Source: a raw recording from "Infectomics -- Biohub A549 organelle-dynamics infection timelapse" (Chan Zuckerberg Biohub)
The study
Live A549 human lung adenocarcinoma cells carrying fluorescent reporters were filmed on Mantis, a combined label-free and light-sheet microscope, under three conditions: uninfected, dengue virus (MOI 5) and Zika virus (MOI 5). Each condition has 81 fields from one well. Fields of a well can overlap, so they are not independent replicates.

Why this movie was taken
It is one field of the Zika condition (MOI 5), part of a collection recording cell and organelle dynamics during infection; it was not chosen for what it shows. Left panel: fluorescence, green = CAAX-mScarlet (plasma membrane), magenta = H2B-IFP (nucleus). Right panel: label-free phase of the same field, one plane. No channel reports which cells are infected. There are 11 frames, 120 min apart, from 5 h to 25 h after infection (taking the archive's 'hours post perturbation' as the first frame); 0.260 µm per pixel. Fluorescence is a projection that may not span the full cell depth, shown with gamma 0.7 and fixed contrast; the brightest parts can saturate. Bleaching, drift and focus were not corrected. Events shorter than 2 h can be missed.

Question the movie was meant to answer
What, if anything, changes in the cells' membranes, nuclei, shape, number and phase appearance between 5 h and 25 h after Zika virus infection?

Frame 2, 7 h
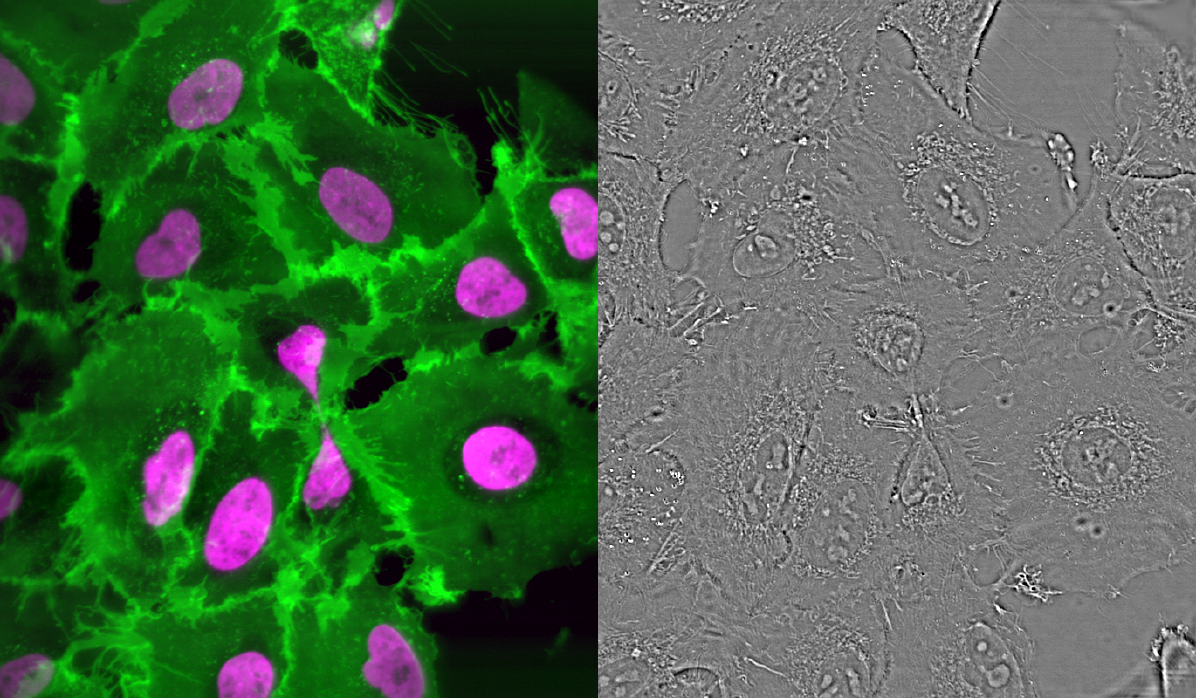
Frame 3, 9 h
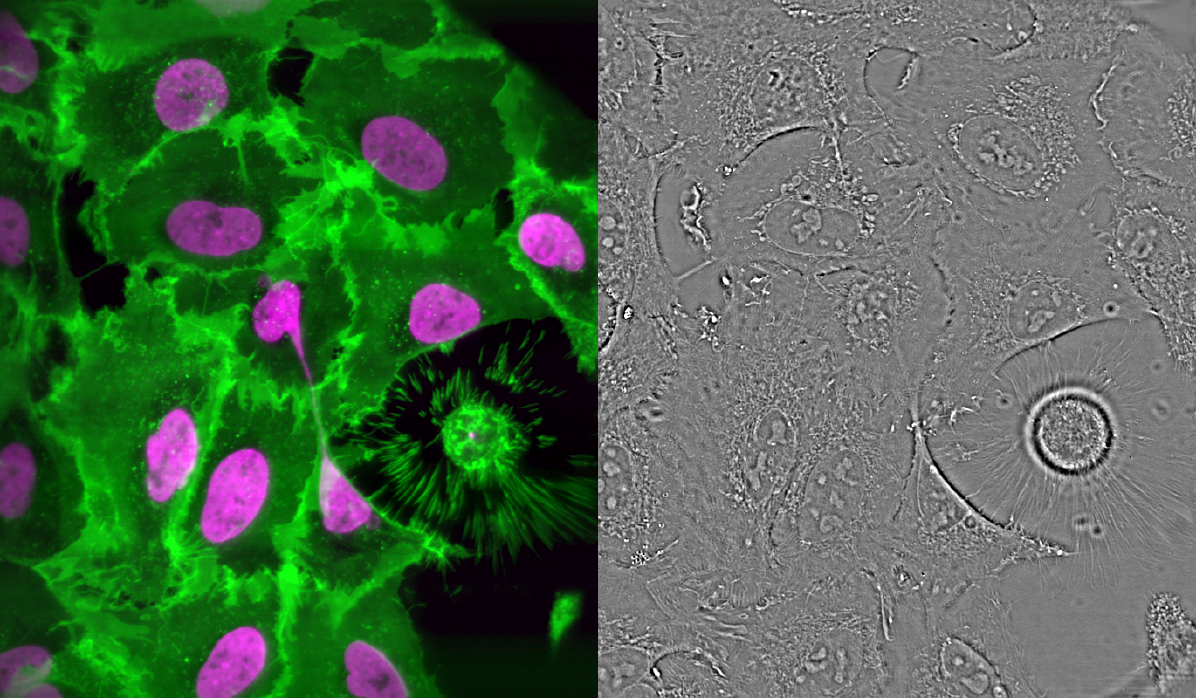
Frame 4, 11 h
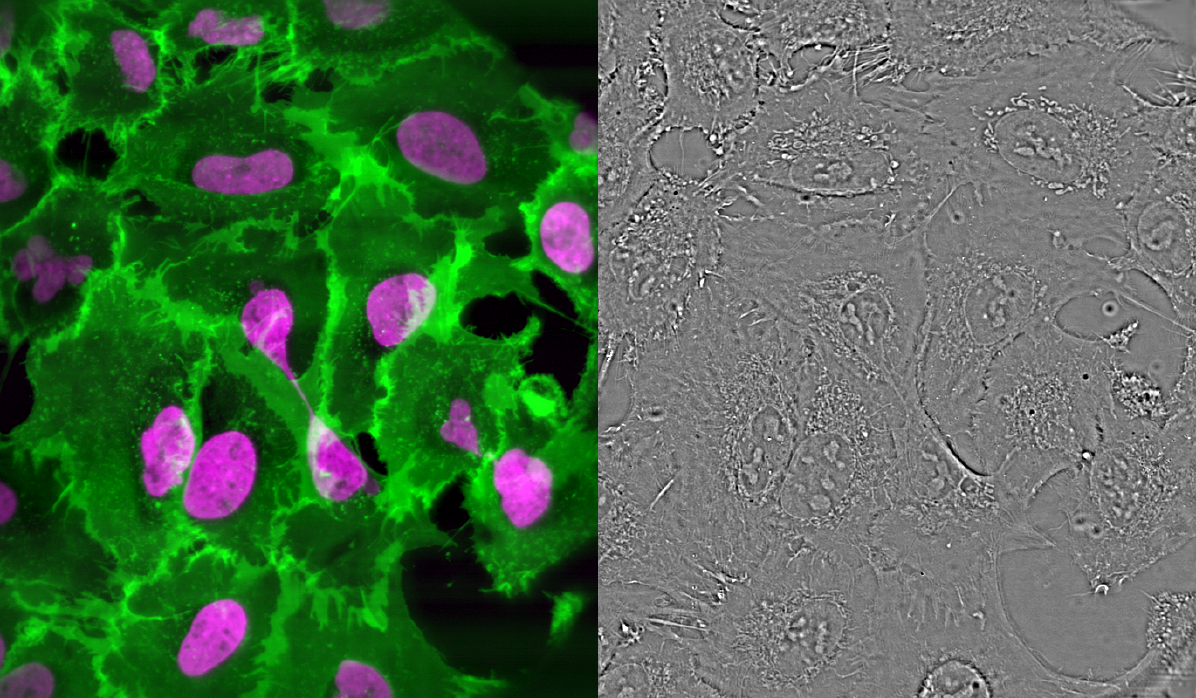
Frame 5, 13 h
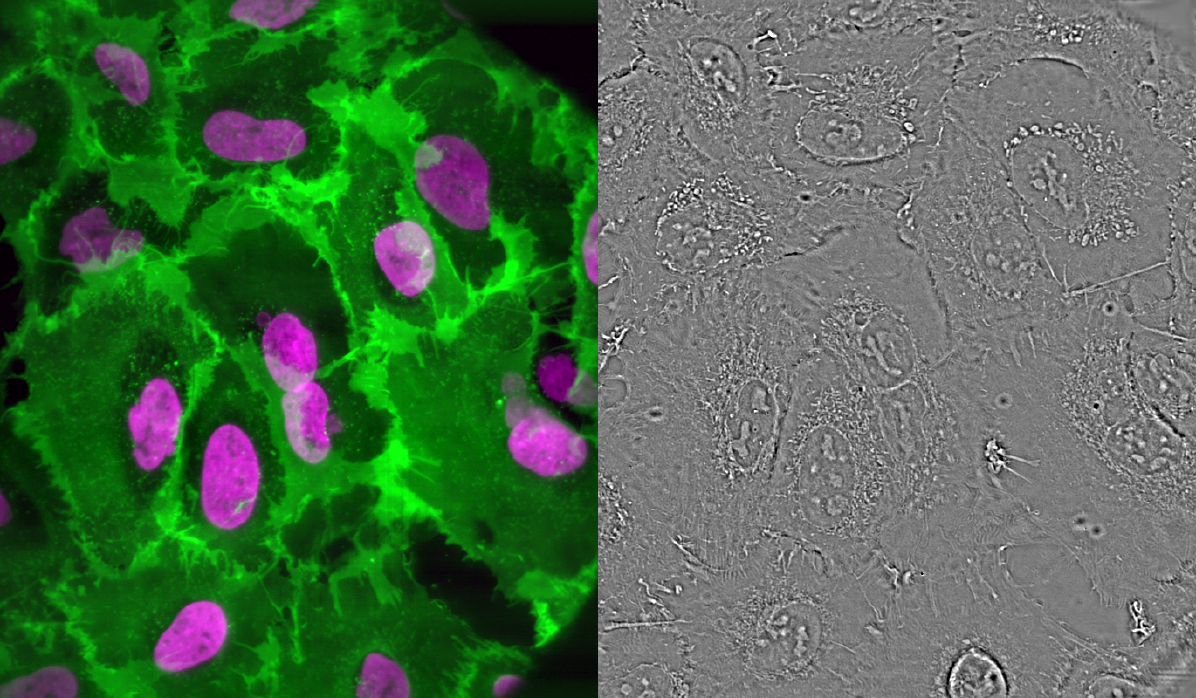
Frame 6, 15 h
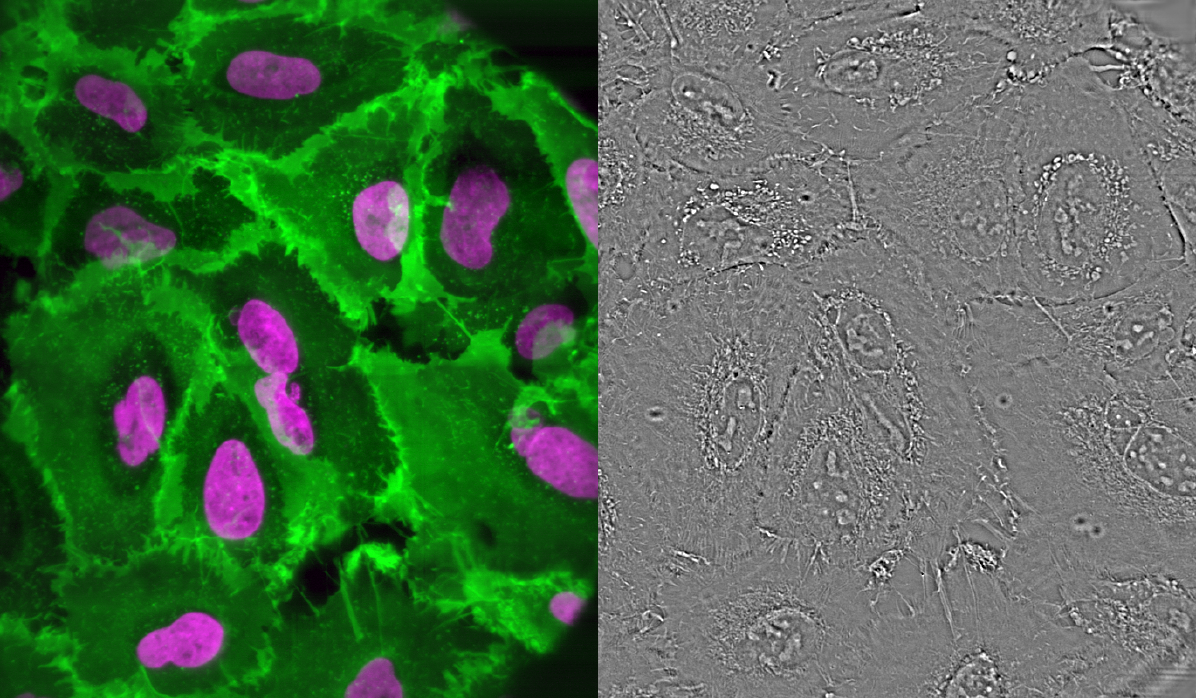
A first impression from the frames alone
A chromatin bridge survives at least 14 h while its two nuclei part, meet and part again. Seen: an H2B strand joins the sister nuclei at 7 h and is long and taut at 9-11 h. It is hidden while the nuclei touch at 13-15 h, then reappears as a short stalk or strand at 17-21 h. Inference: one tether probably persisted and the nuclei moved around it, so the link has slack or recoils without breaking. The lower nucleus is puckered where the strand enters, which suggests load on its envelope. Chromatin bridges and delayed abscission are known. The reversible approach of the nuclei within one lineage is the less familiar part. The notes report a bridge in an uninfected field, so a viral cause is not needed.

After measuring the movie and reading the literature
DNA-tethered sister cells can merge into one cell
In two of three pairs of cells seen joined by a DNA strand, one filmed with Zika virus and two uninfected, the border between the cells later disappeared and their nuclei settled side by side in one cell; the third pair, uninfected, stayed separate.

First, the limits. Merging followed in 2 of 3 bridged pairs, not all. Unbridged sisters were not counted, so the bridge as cause rests on published work. In the main movie the nuclei touched before the border measurably opened, which speaks against merging alone bringing them together.

The reader saw a real thing. A cell in mitosis at 5 h leaves two daughters joined by a strand of chromatin. It is well above noise at 7, 9 and 11 h and is seen again, short, at 17, 19 and 21 h. Nuclear centres go from 33 to 52 um apart, close to 19 um at 13 h, open slightly to 24 um at 17 h and end near 16 um. The second parting is small: a gap of 4-5 um, against 34 um earlier. By 23 h the strand is a spike that fades before the upper nucleus; it may have let go, or lie outside the projection.

What the reader missed is in the membrane channel. At 13 h the lowest membrane barrier between the nuclei is still near that between neighbouring cells (0.237 against a minimum of 0.247). From 15 to 25 h it is below every measured neighbour barrier, and from 17 h no border is seen. The cell has become binucleate.

One uninfected pair in another well takes the same course. A bridge forms by 9 h; the border stands at 19 h with nuclear centres 53 um apart; at 21 h it is gone, the centres are 23 um apart and the strand is still there; the nuclei touch at 23-25 h. A third pair in that field, with a faint strand at 17-19 h, stays two cells with separated nuclei, and the strand is lost; it entered the field already dividing or divided, so its sisterhood is likely, not shown. By eye the other four fields show no bridge. The virus is not required, and rates cannot be compared.

That one strand lasted from 7 to 21 h is inferred (about 80%), since contact hides it at 13-15 h. Tapered nuclei suggest load, as published work reports, but no force was measured, and tether tension remains a live rival for the approach at 13 h.

The record has no paper. The nearest result opened, PMC3343085, already shows unbroken bridges ending in furrow regression and binucleation 4.6-12 h after anaphase, and strings at 21.3 h. Median bridge life of about 10 h is also known. What is left is small: whether a long bridge can shorten intact while its cells merge, seen here at 2 h sampling in one pair.

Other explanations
1. The bridge broke during contact and the 17-21 h strand is a new fold or adhesion: about 15-20%. For: hidden for two frames, granular body beside it. Against: same interface, thin and continuous with both nuclei; the uninfected strand persists to 21 h without an earlier contact.
2. Tension in the tether drew the nuclei together before the border opened: about 30%. For: contact at 13 h before measured border loss; tapered nuclei at 7-11 h. Against: in the uninfected pair approach and border loss share one interval; the third pair's strand did not draw its nuclei together. The uninfected path/chord ratio (0.98-1.03 at 9-19 h, 13 h not measured) gives no evidence of slack, but some curvature is visible by eye, and a straight bridge is also what tension would give. No force was measured.
3. Two separate cells overlapping in projection: about 5%. Against: low barrier in six frames while neighbours keep theirs.
4. Border loss is general in these cells and unrelated to the bridge: about 20%; unbridged pairs were not counted.
5. A Zika effect: under 5% as a requirement. Against: same course in one uninfected pair. Rates cannot be compared.
6. Granular body as collapsed micronucleus or retracted bridge chromatin: not distinguishable.

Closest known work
Nearest: PMC3343085 (2012, passages opened). Same: H2B-GFP filming of human epithelial cells with unbroken bridges; in 22 h films of 14 cells, 3 became binucleate 4.6-12.0 h after anaphase by furrow regression, 4 stayed joined by a nuclear string, 5 completed division after breakage, and strings were still seen 21.3 h after anaphase. Differs: mammary cells, bleomycin-treated in that series; the passages read give no distance between nuclei over time. Left as new: only the measured nuclear approach with the strand still present, in A549, 2 pairs.
PMC7347108 (passages opened). Same: bridges last about 10 h (median) into interphase, with taut and slack segments. Differs: emphasis on breakage by actomyosin.
PMC12528419 (passages opened). Nuclei on bridges are under tension and deformed. Differs: HeLa and BE cells filmed for about 2 h.
PMC12217976 (passages opened). States furrow regression to binucleate progeny as one outcome of an unresolved bridge.
PMC2851613 (passages opened). HeLa H2B-GFP: micronuclei and buds form from bridges.
PMC5180086 (passages opened). Zika causes lagging chromosomes and micronuclei in neural progenitors; none of the passages read describes a persistent bridge.
PMC8699595 (not opened; abstract only). Review of the abscission checkpoint.

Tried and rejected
Micronucleus positions as markers of nuclear rotation: by eye the upper one shifts from top to bottom of its nucleus, but it kept no fixed angle to the bridge root, so no rotation is claimed. The path tracer at 23-25 h took the shortest gap and missed the strand, and at 17 h ran along a nuclear edge; replaced by a strand-following profile. Path/chord cannot show slack in a bridge only 4 um long. My first report dated the border to 15 h by eye and missed the fate of the third pair; checks corrected both. In a check the pair barrier was below the neighbour median at 9 and 13 h in the main movie and at 7 and 13 h in the uninfected one, so a single frame is weak evidence and I rely on runs of frames. Bridge frequency by condition and border loss in unbridged pairs were not counted.

